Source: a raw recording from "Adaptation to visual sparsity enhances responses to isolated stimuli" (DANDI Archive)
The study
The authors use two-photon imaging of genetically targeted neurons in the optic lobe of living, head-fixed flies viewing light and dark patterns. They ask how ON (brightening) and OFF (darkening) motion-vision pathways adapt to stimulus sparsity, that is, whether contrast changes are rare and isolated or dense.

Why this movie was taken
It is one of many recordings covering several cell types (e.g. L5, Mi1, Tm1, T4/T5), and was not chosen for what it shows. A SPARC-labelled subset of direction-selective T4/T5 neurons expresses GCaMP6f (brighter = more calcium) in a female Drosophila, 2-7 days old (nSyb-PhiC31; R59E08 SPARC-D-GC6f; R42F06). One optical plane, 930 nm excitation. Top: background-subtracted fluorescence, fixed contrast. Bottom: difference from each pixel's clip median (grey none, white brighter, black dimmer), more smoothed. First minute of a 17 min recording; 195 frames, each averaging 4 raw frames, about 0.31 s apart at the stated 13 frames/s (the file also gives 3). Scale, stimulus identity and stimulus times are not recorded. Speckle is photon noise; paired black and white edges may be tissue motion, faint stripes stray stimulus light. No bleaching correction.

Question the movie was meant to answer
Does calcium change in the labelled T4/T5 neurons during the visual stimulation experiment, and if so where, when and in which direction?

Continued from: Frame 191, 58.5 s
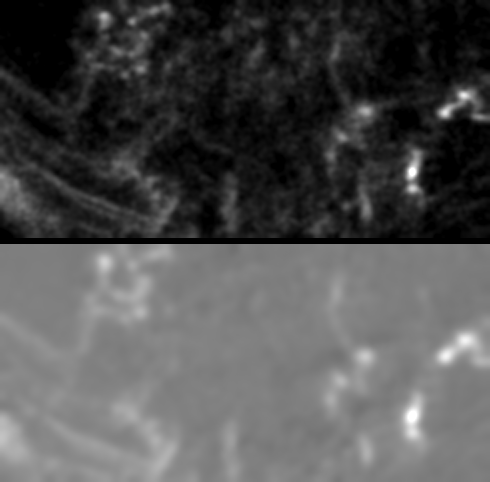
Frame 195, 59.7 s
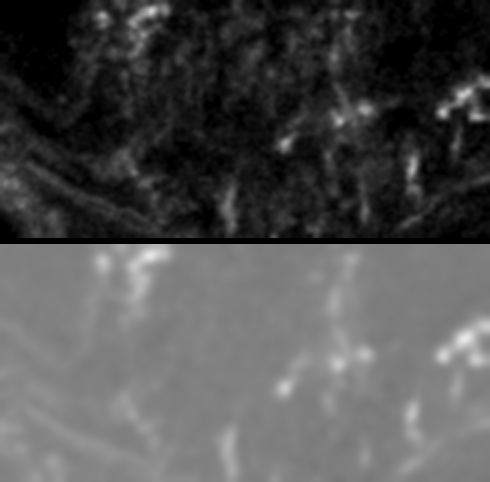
Part of this broad bout now resolves into the familiar handover of calcium entry away from the far margin, while other labelled T4/T5 arbors stay driven. The round swelling peaks at 59.1-59.4 s and has lost much of its signal by 59.7 s. A neighbouring punctum then gains, and a punctum on a curved process further along goes from barely visible at 59.1 s to clear by 59.4 s and brighter at 59.7 s. This order resembles the bouts near 34 and 47 s, so an edge crossing successive receptive fields is again plausible here. The same spot on the curved process also brightened at 10.8 s, late in the earlier bout that shared these arbors, which further supports a repeated stimulus. Simultaneous activity elsewhere still requires a wider stimulus or several preferred directions.

The elongated process falls from saturation at 59.1 s but stays moderately active, and the far-margin arbor remains bright throughout, probably through longer-lasting input. In the cluster at the opposite end, activity shifts toward its uppermost puncta, which peak at 59.4 s while the lower ones fade, so different processes there may be driven in turn. The left-edge cluster fades and a far-margin fibre appears at about the same time; a focal shift may contribute, but cannot be separated from real calcium changes here.

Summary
T4 and T5 neurons compare inputs from neighbouring columns to compute local motion of brightening and darkening edges, respectively. In this sparsely labelled subset, GCaMP6f reports brief calcium entry in individual arbors against a mostly quiet neuropil. Two arbors and a punctate cluster were active in the first seconds. Bouts then began near 8.6, 20.6, 32.9, 45.2 and 57.5 s, about 12.2 s apart, each starting at the far margin. Within them, calcium passed between neighbouring arbors about every 0.3 s: toward the far margin at 11.4-14.2 and 22.8-25.2 s, along the same path, and away from it near 34-36 and 46-49 s, and again, weakly, near 59 s. The last bout relit largely the same arbors and fibres as the one at 9-10 s. Recordings from two other flies with labelled T4/T5 cells also show strong activity near 12, 24 and 47-48 s. A timed stimulus with edges crossing successive receptive fields explains this best. Some arbors, such as the hooked process at 14-19 and 34-38 s, stayed driven outside these sequences, so one narrow edge does not explain everything. Slight tissue movement accompanied the bouts, but many thin fibres lit up with their arbors and are probably active neurites.

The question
Calcium does change, so the movie clearly answers whether, where and when, but only partly answers how this relates to stimulation. The labelled arbors are near rest at 0.0 s. The largest local rises come at about 12.5, 25.2, 34-35, 46.8 and 58.5-59.4 s, in different sets of puncta and processes, many along the lower and far-margin parts of the neuropil. Activity is almost gone near 20, 30-32, 40-44 and 57 s; the last bout is still under way when the clip ends. The clear responses are rises followed by return toward rest. The few dips below the median could be tissue movement, so inhibition is not shown. Without stimulus records, I cannot assign responses to ON or OFF motion, directions or T4 versus T5, or test adaptation to sparsity.

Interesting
1. Two waves ran one way and the next two the other way, and the starting pattern returned after about 49 s, four bout intervals. Successive waves in one direction lit partly different arbors. Two directions of motion, each with bright and dark edges, would give such a four-part cycle, with T4 and T5 cells responding in turn. Confidence in the repeat is moderate to high, though only one cycle is seen; confidence in this cause is low. Stimulus times, or the rest of the recording, would test it.

2. Two separated rows advanced in step at 46.5-48.0 s, and deeper patches accompanied the wave from 23.7 s. They may be two retinotopic layers, or two compartments of the same columns. Confidence is moderate. Volumetric imaging with anatomical layer markers, or tracing single cells, would tell.

3. Some signals outlasted the waves: the tailed mid-neuropil process at 26 and 48-51 s, during waves in opposite directions, the distant arbor at 36-39 s, and a pair of puncta at the end opposite the far margin at 27-31 and 50-55 s. Late local drive, weak direction selectivity or slow calcium clearance could cause this. Confidence in the tails is moderate, and in the cause low. Voltage and calcium imaging during brief edges in several directions followed by a blank screen would separate them.

